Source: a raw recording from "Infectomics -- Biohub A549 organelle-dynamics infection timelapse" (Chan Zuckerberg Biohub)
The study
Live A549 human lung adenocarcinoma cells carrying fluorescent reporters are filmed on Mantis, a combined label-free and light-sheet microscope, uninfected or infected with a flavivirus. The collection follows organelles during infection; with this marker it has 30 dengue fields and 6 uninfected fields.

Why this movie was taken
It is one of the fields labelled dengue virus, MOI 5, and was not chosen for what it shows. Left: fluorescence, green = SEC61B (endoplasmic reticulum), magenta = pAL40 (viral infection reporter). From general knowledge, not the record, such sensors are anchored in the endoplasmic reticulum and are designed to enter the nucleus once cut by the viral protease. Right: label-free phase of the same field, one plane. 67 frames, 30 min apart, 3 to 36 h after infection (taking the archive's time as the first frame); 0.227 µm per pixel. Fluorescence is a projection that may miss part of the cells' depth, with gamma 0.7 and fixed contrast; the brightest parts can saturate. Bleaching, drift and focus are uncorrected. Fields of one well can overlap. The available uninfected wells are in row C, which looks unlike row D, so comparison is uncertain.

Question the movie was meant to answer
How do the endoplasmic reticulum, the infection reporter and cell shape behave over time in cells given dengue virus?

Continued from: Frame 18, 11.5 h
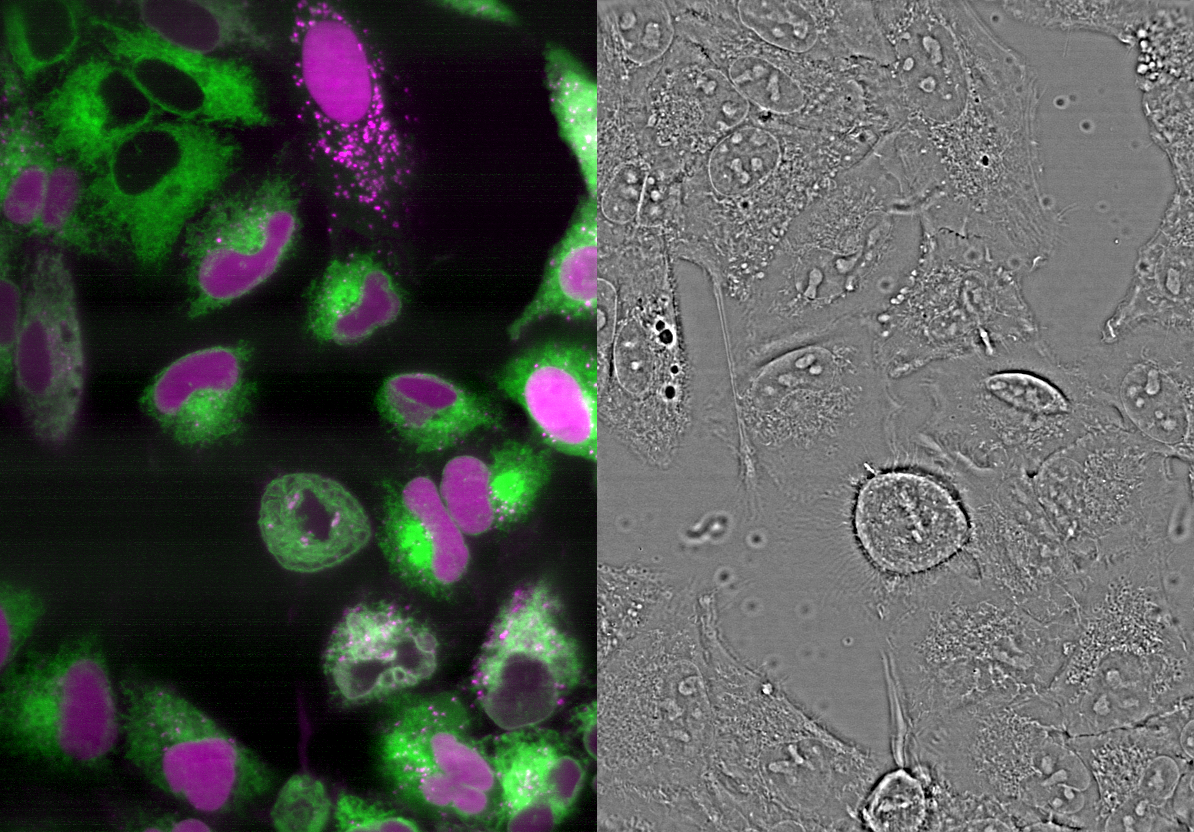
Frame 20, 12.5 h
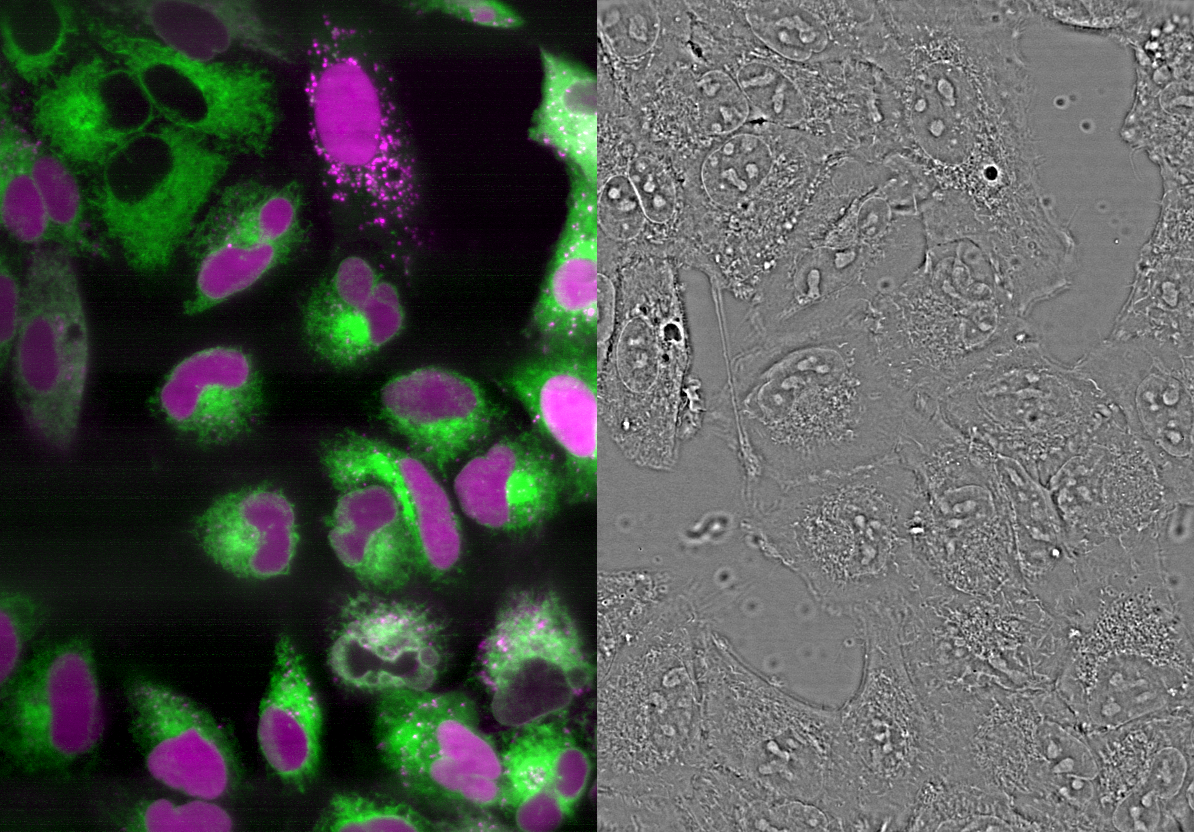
Nuclear sensor is now general among cells that express it visibly, dividing or not. Nondividing cells along the bottom, the upper right-edge cell and the binucleate cell have all filled their nuclei as their cytoplasmic signal fell, as expected if protease moves sensor from ER to nucleus. The exceptions are the rosette cell and its SEC61B-rich neighbour, whose nuclei stay dark although their cytoplasm contains sensor.

The kidney-nucleus cell completes division: by 12 h two spread daughters have rebuilt ER-bounded, lobed nuclei containing sensor, and half an hour later these have expanded into crescents with ER packed into the concave side. This confirms the metaphase reading. The lowest cell also respreads by 12 h, but as a tapered body with one visible nucleus, so its rounding was probably reversible contraction, although a daughter outside the field cannot be excluded.

Nuclei also deform without mitosis: two small cells above develop separate-looking lobes, perhaps as centrosomal ER and cytoskeletal forces indent a pliable envelope. The rosette's lobes now form a connected irregular space with small side compartments, which makes a misshapen nucleus more likely than ER vacuoles. Such lobing in several cells is not a dengue signature by itself.

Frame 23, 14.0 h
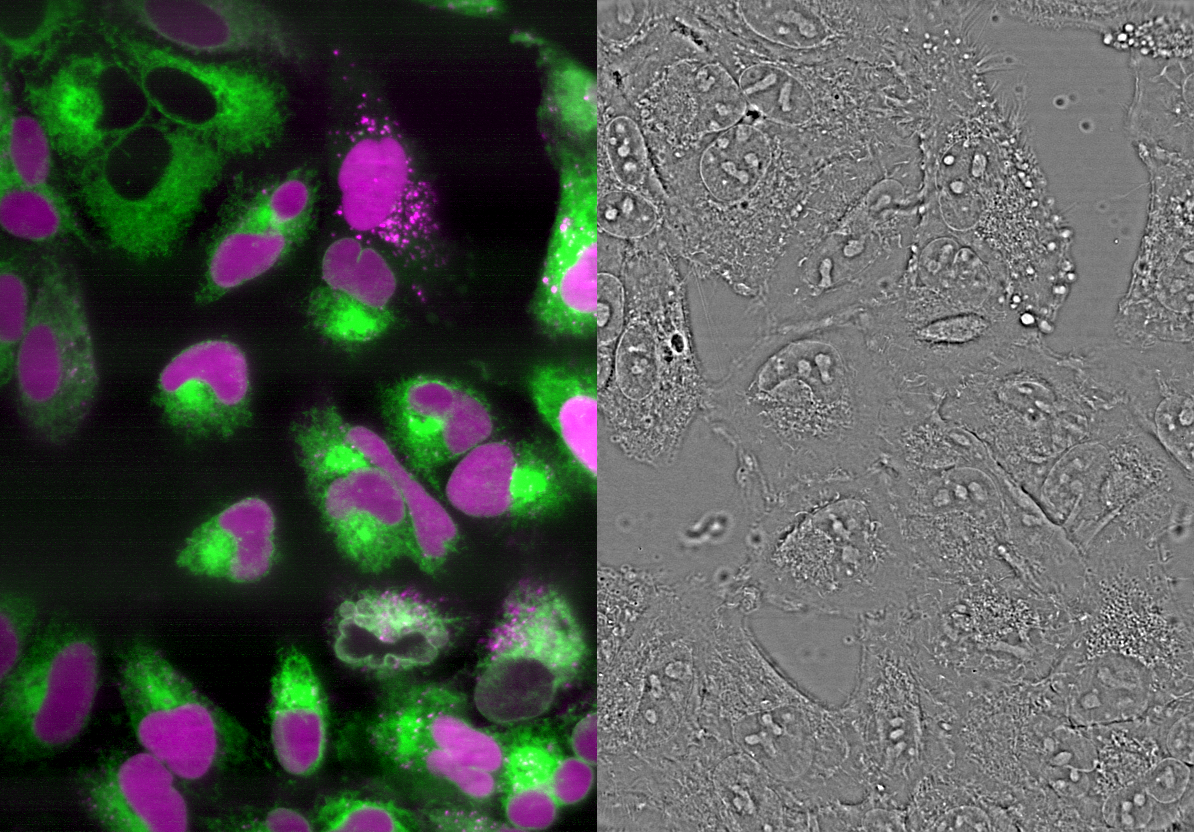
Many cells are gathering their ER into a compact mass beside the nucleus, and the nucleus yields to it. The brightest ER in a cell, relative to its typical ER, has risen by about 60% since 9 h. The lower daughter of the oval-nucleus cell shows the order best: a shallow notch at 13 h, a crescent by 13.5 h and a folded, two-lobed nucleus by 14 h, with dense SEC61B in the fold and no mitosis. The compaction follows sensor entry by a few hours, and a probably uninfected field from the same plate row shows no such rise, so a viral cause is likely. In other cells, Zika virus gathers ER clusters into main perinuclear replication compartments without needing microtubules [PMC10754076]. Transport to the centrosome remains possible. One daughter loses its crescent and keeps a flattened side against the ER, so the indentation can relax. The small three-lobed nucleus likewise becomes one body with a cleft, supporting folding over fragmentation.

The sensor-rich cell shifts its nucleus and puncta toward that neighbour as its free edge draws in, leaving refractile beads and fine fibres; retraction or early blebbing is possible. The long anchored tail breaks between 13.5 and 14 h, probably detaching at last.

Most cells with visible sensor now have filled nuclei, while the SEC61B-rich cluster, the rosette cell and its neighbour stay dark.

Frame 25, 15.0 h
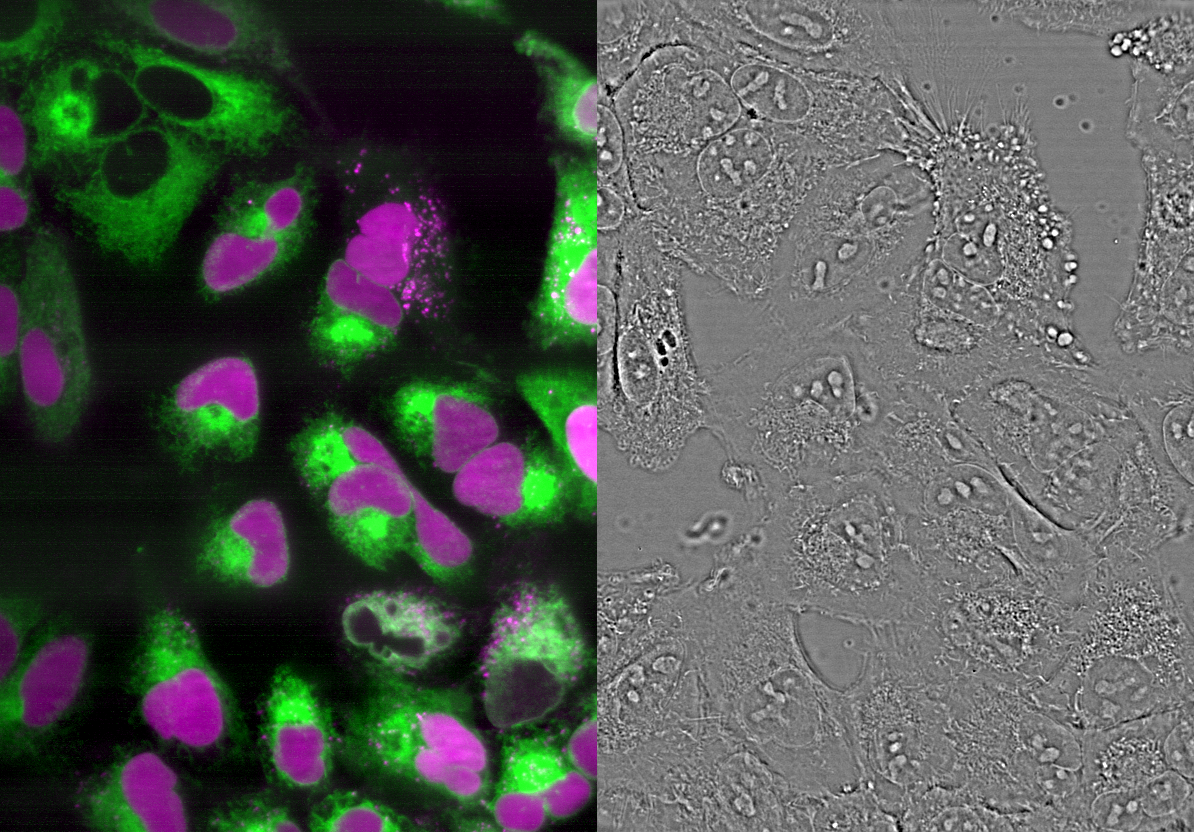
The nuclei are still being reshaped by ER and neighbours, without mitosis. The small nucleus folded around dense SEC61B at 14 h opens into one notched body by 14.5 h and a smoother nucleus with a flat, ER-facing side by 15 h. This confirms reversible folding. Beside it, the rod-shaped nucleus becomes a dumbbell whose waist lies against an adjacent nucleus, probably squeezed by crowding. Several juxtanuclear ER masses now surround small SEC61B-poor spaces; Golgi, centrosomal material or vacuoles could fill them, and a viral origin is unproven.

The sensor-rich cell keeps contracting. Its upper edge draws in, leaving a fan of retraction fibres, while its nucleus shortens, becomes lobed and presses against the neighbour's now band-like nucleus. Its refractile beads persist, so cell stress is possible, but it remains attached.

A lobed nucleus in the lower right group, filling since about 8.5 h, brightens by another quarter and becomes one of the brightest in the field. SEC61B over it does not rise, so continued sensor release is likelier than thickening. The SEC61B-rich cluster, the rosette cell and its neighbour keep dark nuclei.

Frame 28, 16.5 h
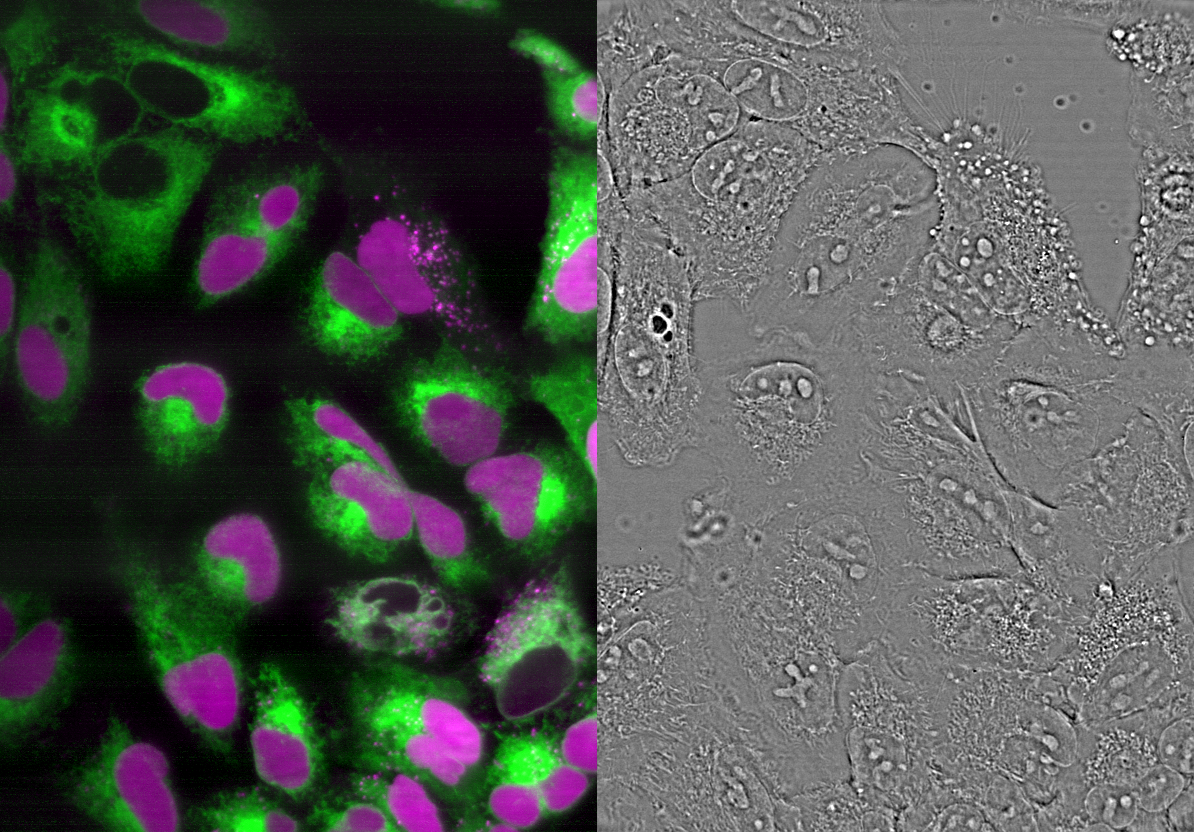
The juxtanuclear ER is redistributing in some cells and holding in others. In the lower group, the neighbour of the tapered cell loosens its ER from 15.5 h and extends it as a thin network, while the adjacent gap narrows and closes; this cell is probably spreading, drawing ER outward with its edge. The tapered cell itself keeps a compact ER cap. Above the lower right group, two adjacent cells from different divisions also differ: the daughter of the oval-nucleus cell rounds up its nucleus as its dense ER broadens into an arc, while the daughter of the notched-nucleus cell, beside ER that stays compact, becomes lobed by 16 h. Infection may gather the ER, but local shape, spreading and crowding evidently decide how long each mass stays compact and how the nucleus yields.

The lobed lower-right nucleus stays very bright. The sensor-rich cell's nucleus smooths and dims, but its cytoplasmic sensor dims in proportion, so the nucleus still holds more than twice the signal around it and its protease reading stands. The cell remains attached while its refractile beads multiply along the free edge, suggesting retraction or stress.

The rosette's lobes keep shifting, and the SEC61B-rich cluster's nuclei stay dark.

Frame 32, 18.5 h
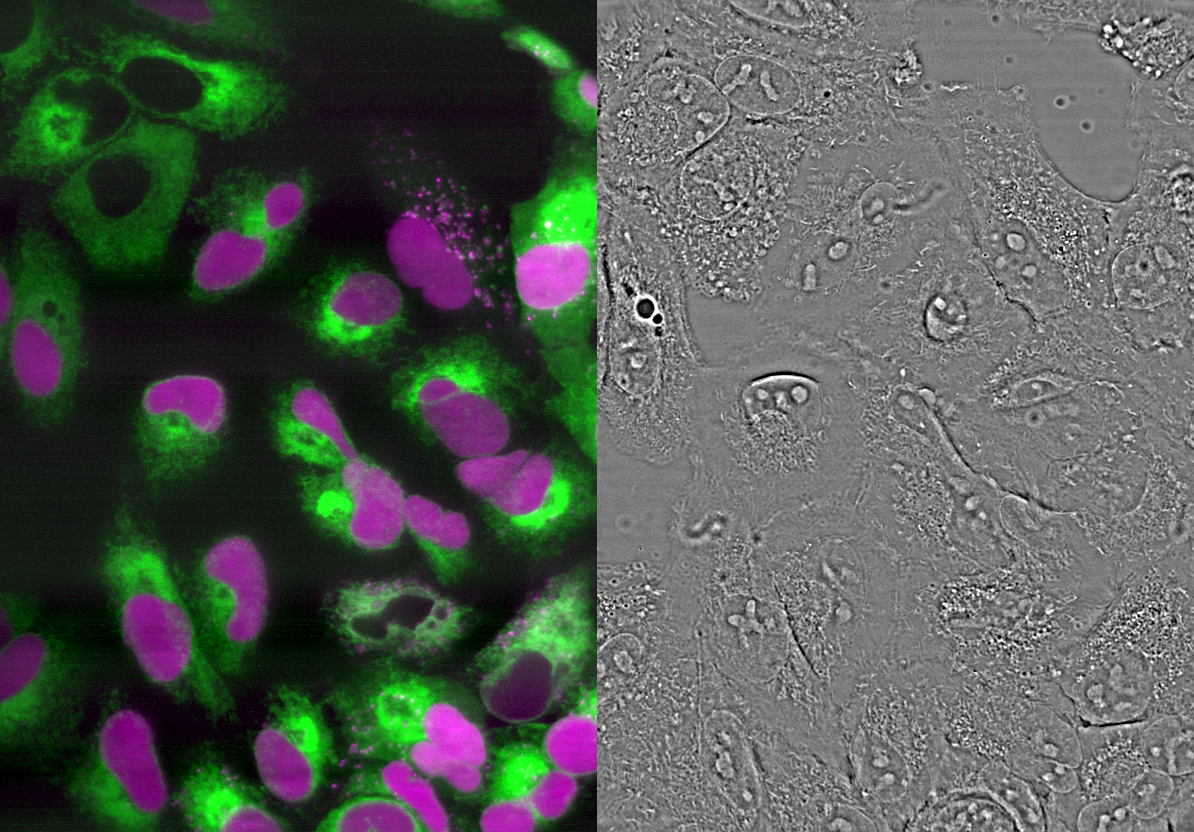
The sensor-rich cell recovers and advances into the gap, so its earlier contraction was reversible and my suggestion of stress looks weaker. The refractile beads along its free edge still crowd there at 17 h but are mostly gone by 17.5 h; a thin, sparsely ER-filled lamella then spreads forward and narrows the gap by 18.5 h, probably through renewed actin assembly and adhesion. Its pressed neighbour is released: that nucleus goes from a band to an oval, then rounds and separates, supporting crowding as the cause of its deformation.

The two adjacent cells above the lower right group both fold their nuclei. The one that had rounded develops a crease by 17.5 h and a small lobe beside dense ER by 18.5 h, so their opposite behaviour was only temporary.

The upper right-edge cell moves further into view with a bright, sensor-filled nucleus and a dense SEC61B mass beside it. It is not the cell that filled first at the right edge: that lower neighbour has been slipping out of the field since about 15 h. The upper cell filled more slowly, over about 9 to 14 h, and its steady level now fits a sensor pool already largely released. The lobed lower-right nucleus stays bright, and the SEC61B-rich cluster's nuclei stay dark.

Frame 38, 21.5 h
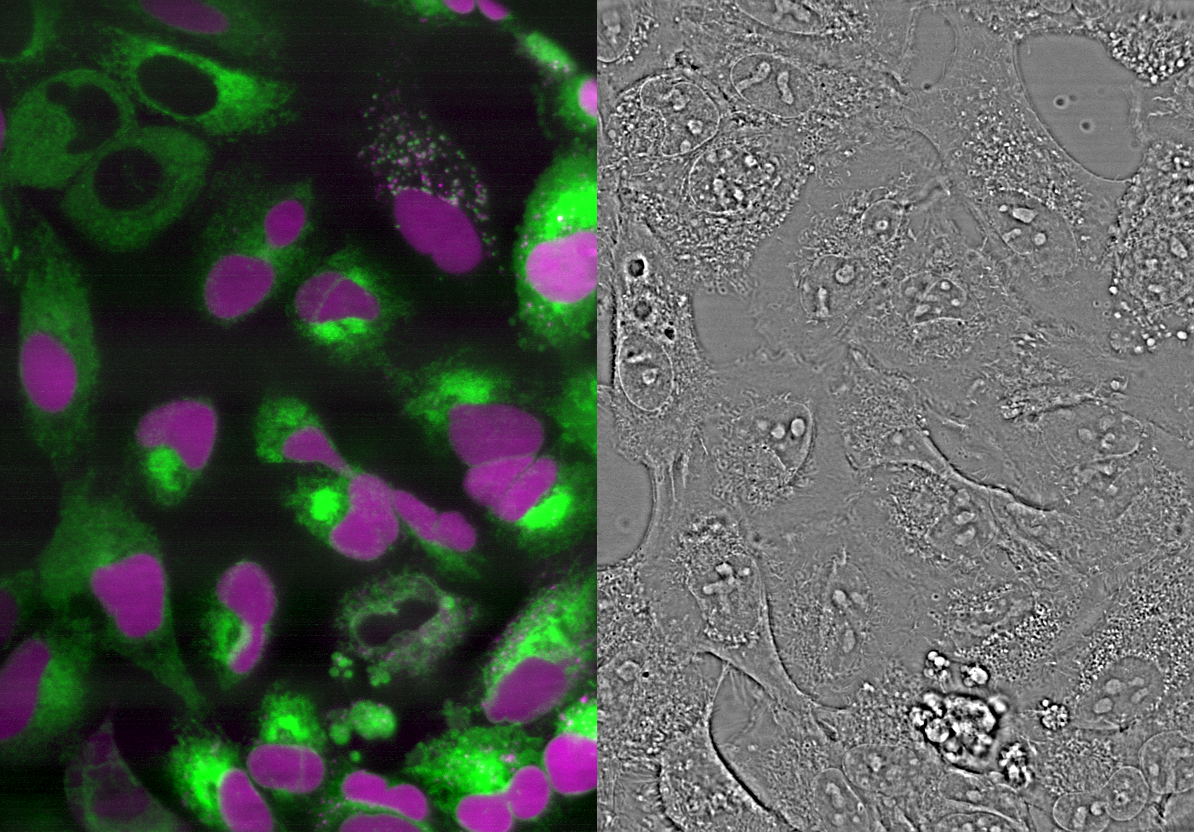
The lobed-nucleus cell of the lower right group dies, the first clear cell death here and in one of the cells with most nuclear sensor. Its compact juxtanuclear ER loosens by 20 h and spreads almost evenly through the cell by 20.5 h while its nucleus stays bright. Between 21 and 21.5 h the cell breaks into refractile, SEC61B-filled bodies and its nuclear sensor signal disappears. Such blebbing and fragmentation fit apoptosis, probably promoted by infection, but without a caspase or viral marker the cause stays open. ER dispersal alone does not commit a cell to death: the SEC61B-rich cluster also disperses its ER by 20 h, survives, and one member regathers it.

The SEC61B-rich cell right of the rosette becomes a late responder. Its dim nucleus deforms at 19 h, then fills with sensor, almost threefold brighter by 21.5 h, without mitosis while its cytoplasmic sensor falls, as expected if cleaved sensor moves inward. It lags most neighbours by about ten hours, so protease onset varies between cells, perhaps because it was infected later or slowly. The rosette's compartments largely merge into one elongated, still-dark space, again favouring a misshapen nucleus.

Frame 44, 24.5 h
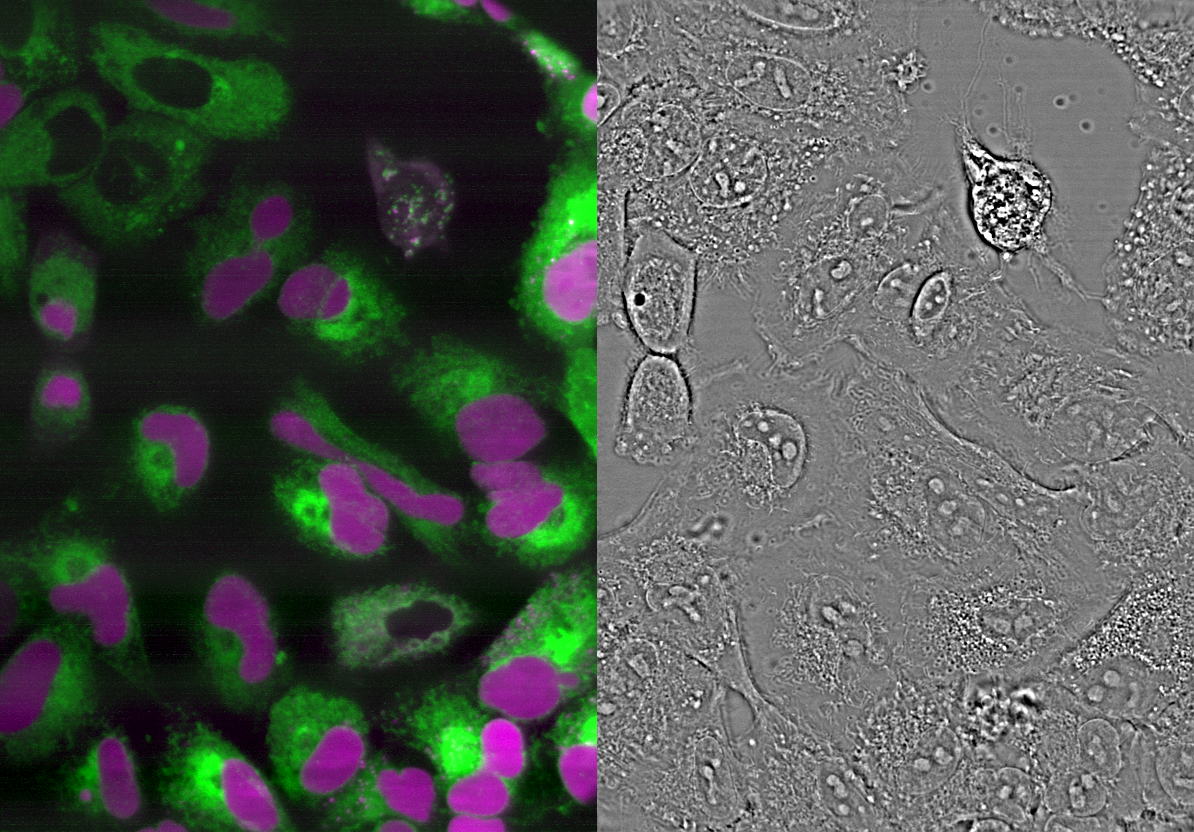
The sensor-rich cell dies. Still spread with a filled nucleus at 21.5 h, it is a mass of refractile blebs by 22 h. Its nuclear sensor has vanished, probably dispersed or lost as nuclear and plasma membranes fail. The blebs become beaded projections by 23 h, then gather into a shrunken body on retraction fibres. Its earlier recovery therefore only preceded death. Apoptosis fits, and both cells that have died so far had long held sensor in their nuclei, which makes infection a likely but unproven cause. The first dead cell's fragments dwindle, perhaps through lysis, detachment or uptake by neighbours.

Cells with filled nuclei still divide. A lower-left cell loses its nuclear sensor into the cytoplasm as it contracts at 21.5 h, is a ball with a plate-like core at 22 h, and by 22.5 h at least one daughter has refilled its nucleus; a small sensor-filled body beside it may be a micronucleus from a lagging chromosome. The left-edge cell rounds by 24 h with its sensor dispersed, then cleaves by 24.5 h into two daughters whose small nuclei already concentrate sensor.

The rosette cell's space becomes a compact, notched oval with nucleolus-like bodies in phase, strongly supporting a remodelled nucleus. It stays dark, while the upper right-edge cell and the late responder beside the rosette remain bright.

